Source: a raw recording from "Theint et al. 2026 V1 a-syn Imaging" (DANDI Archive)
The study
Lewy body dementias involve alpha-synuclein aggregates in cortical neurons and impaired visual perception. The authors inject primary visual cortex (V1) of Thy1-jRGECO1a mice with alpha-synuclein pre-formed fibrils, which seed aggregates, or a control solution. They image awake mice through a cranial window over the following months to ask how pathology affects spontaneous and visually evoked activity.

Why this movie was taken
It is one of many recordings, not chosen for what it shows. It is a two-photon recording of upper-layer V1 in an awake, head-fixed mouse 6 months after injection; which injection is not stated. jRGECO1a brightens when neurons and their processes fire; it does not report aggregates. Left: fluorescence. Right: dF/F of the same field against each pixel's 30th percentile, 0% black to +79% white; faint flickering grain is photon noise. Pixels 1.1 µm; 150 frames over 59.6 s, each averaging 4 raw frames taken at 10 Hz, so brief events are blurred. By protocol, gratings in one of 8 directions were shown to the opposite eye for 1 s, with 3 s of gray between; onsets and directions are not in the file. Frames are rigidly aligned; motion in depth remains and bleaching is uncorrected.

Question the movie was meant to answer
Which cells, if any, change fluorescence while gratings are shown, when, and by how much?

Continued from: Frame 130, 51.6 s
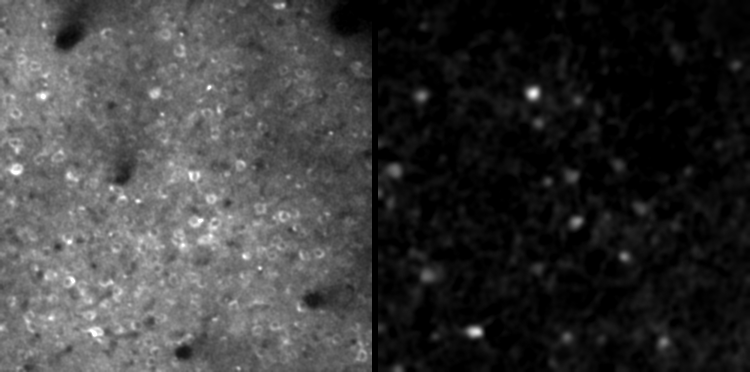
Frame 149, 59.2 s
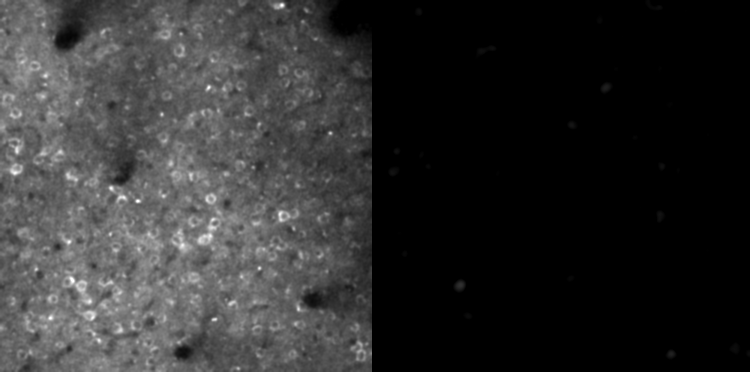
A broad group fires at 52.4 s, single neurons take over, and the network then falls almost silent. The left-edge cell, moderately raised at 51.6 s, saturates from 52.4 through 53.2 s and is near baseline by 54.0 s. Over a second of saturation implies sustained firing, and its resting ring stays visible. At 52.4 s a soma right of the mid-left vessel also nears the top of the scale, a lower-left cell remains bright and neuropil rises across the field. A nearby upper-left soma is raised at 52.8 s, with a faint curved line running toward the left-edge cell, probably a dendrite of one of them.

The soma just right of the mid-left vessel, the one that burst at 30.0 s, saturates at 53.6 and 54.0 s while neuropil is dark, favouring cell-specific firing. A neighbour above the vessel saturates for one frame at 54.8 s. Somata and neuropil are almost all below baseline at 56.8 to 57.2 s, partly recover at 58.0 s, when two upper-left cells and one on the right rise, and fall again by 59.2 s. That recovery rules out bleaching alone, and the ring pattern is stable throughout, so fluctuating shared input fits better than depth motion. Many cells changed, some beyond 79% dF/F, but without onsets none can be firmly assigned to a grating.

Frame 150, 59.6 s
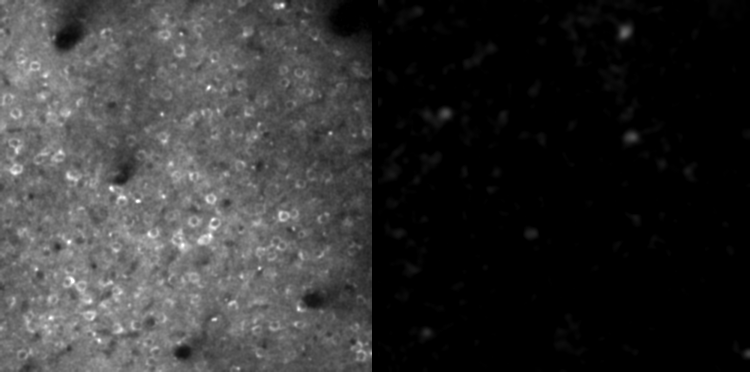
The network stays quiet at the end of the recording, with a few different cells now modestly raised. The lower-left soma that was weakly raised at 59.2 s, at about 14%, drops to near baseline. Meanwhile, a soma at the upper right rises to about 30% and one right of centre and one in the upper left to a little over 20%, none nearing the top of the dF/F scale. Calcium clearance plus weak new firing could explain this turnover, since a few spikes would probably lift this sensor only modestly.

Depth motion cannot be excluded for changes this small, particularly in the upper left, where a filled patch appears with no clear earlier ring. However, the ring pattern as a whole changes no more than between ordinary frames, so weak firing is at least as likely. A cell near the centre brightens in place but by only about 10%, close to the photon noise, and is poor evidence either way. Neuropil recovers only in patches, so field-wide input is probably weak. A change this small cannot be assigned to a grating.

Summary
Pyramidal neurons in V1 admit calcium when they spike, and jRGECO1a reports this as brightening of somata and sometimes dendrites. Here activity passed among small, scattered groups, mostly in bursts lasting one to a few averaged frames. A central neuron passed 60% dF/F at 1.2 s and the 79% ceiling at 1.6 s. Broader groups fired at 8.0, 19.2, 30.0, 45.2 and 52.4 s as neuropil rose, probably through shared input or a change in the animal's state. One upper-left neuron fired six strong episodes, near 7.2, 15.6, 27.6, 32.0, 38.8 and 51.2 s, with thin processes lighting clearly in several. A lower-left soma fired near 8.0, 15.6 and 18.8 s and repeatedly from 34.0 to 36.0 s. Near-silent periods came between, for example around 18.0, 33.2, 48.4 and 57.2 s. The animal probably moved at 5.6 s and on and off from 21.6 to 27.2 s, when weak changes are unreliable; most other field-wide falls left the ring pattern stable, so large depth shifts are unlikely there.

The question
The movie answers this partly. Many neurons changed fluorescence, and when and by how much can be read to within 0.4 s, from weak rises to beyond the 79% ceiling, where true peaks are hidden. Onsets and directions are missing, so no response can be assigned to a particular grating, but two signals carry the 4-s cycle. Neuropil has its strongest rhythm at 3.9 to 4.0 s, about 3.5% above its running mean every fourth second (4.0, 8.0, 20.0 and 32.0 s are clear peaks). This is probably a weak visual response, modest statistically (p about 0.03) and clearest before 34 s. Another grating recording of this mouse shows the same rhythm more strongly, while its black-screen recording shows no such peak; in other V1 work, neuropil follows gratings more reliably than nearby somata (PMC5519560). The best single cell is the upper-left neuron: its six onsets share a phase of the 4-s cycle within about 1 s, which chance gives in under 1% of trials for one preselected cell, though it was picked from several. The corner-vessel cell is one neuron, not two; its first five onsets were 4.0 to 4.4 s apart, but later ones strayed. Soma onsets pooled over the field showed no locking, so most firing probably did not follow the gratings. Injection type and pathology cannot be inferred.

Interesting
1. Three distant neurons, the upper-left cell, a lower-right corner cell and a lower-left cell, fired together around 8.0 s and again at 15.6 s, and the first two again at 27.6 to 28.4 s. They could share tuning or state-dependent input. I am confident of the recurrence, unsure of the cause. Known gratings and many trials would decide. Two neighbouring lower-left cells also rose together at 8.8 and 34.4 s but separated at 21.2, 35.6 and 41.6 s, so contamination alone does not explain them.

2. Calcium reached thin processes on both sides of the upper-left soma at 15.6, 27.6 and 31.6 to 32.0 s, and was fainter there at 38.8 and 51.2 s, when neuropil was dark. Back-propagating spikes would explain this, with dendritic spikes as an alternative and lower shared background as a simple reason for the faint cases. I am confident that it fired, less so about the mechanism. Fast dendritic imaging with somatic recording would show which compartment leads.

3. Neuropil carries the stimulus rhythm although most somata do not, and it stays dark during some strong somatic bursts, as at 38.8 s. Visual input may reach axons and dendrites widely while only a few cells cross threshold. My confidence is moderate to low, because state also moves neuropil. Stimulus times, pupil and running records and a calcium-insensitive reference fluorophore would separate these.

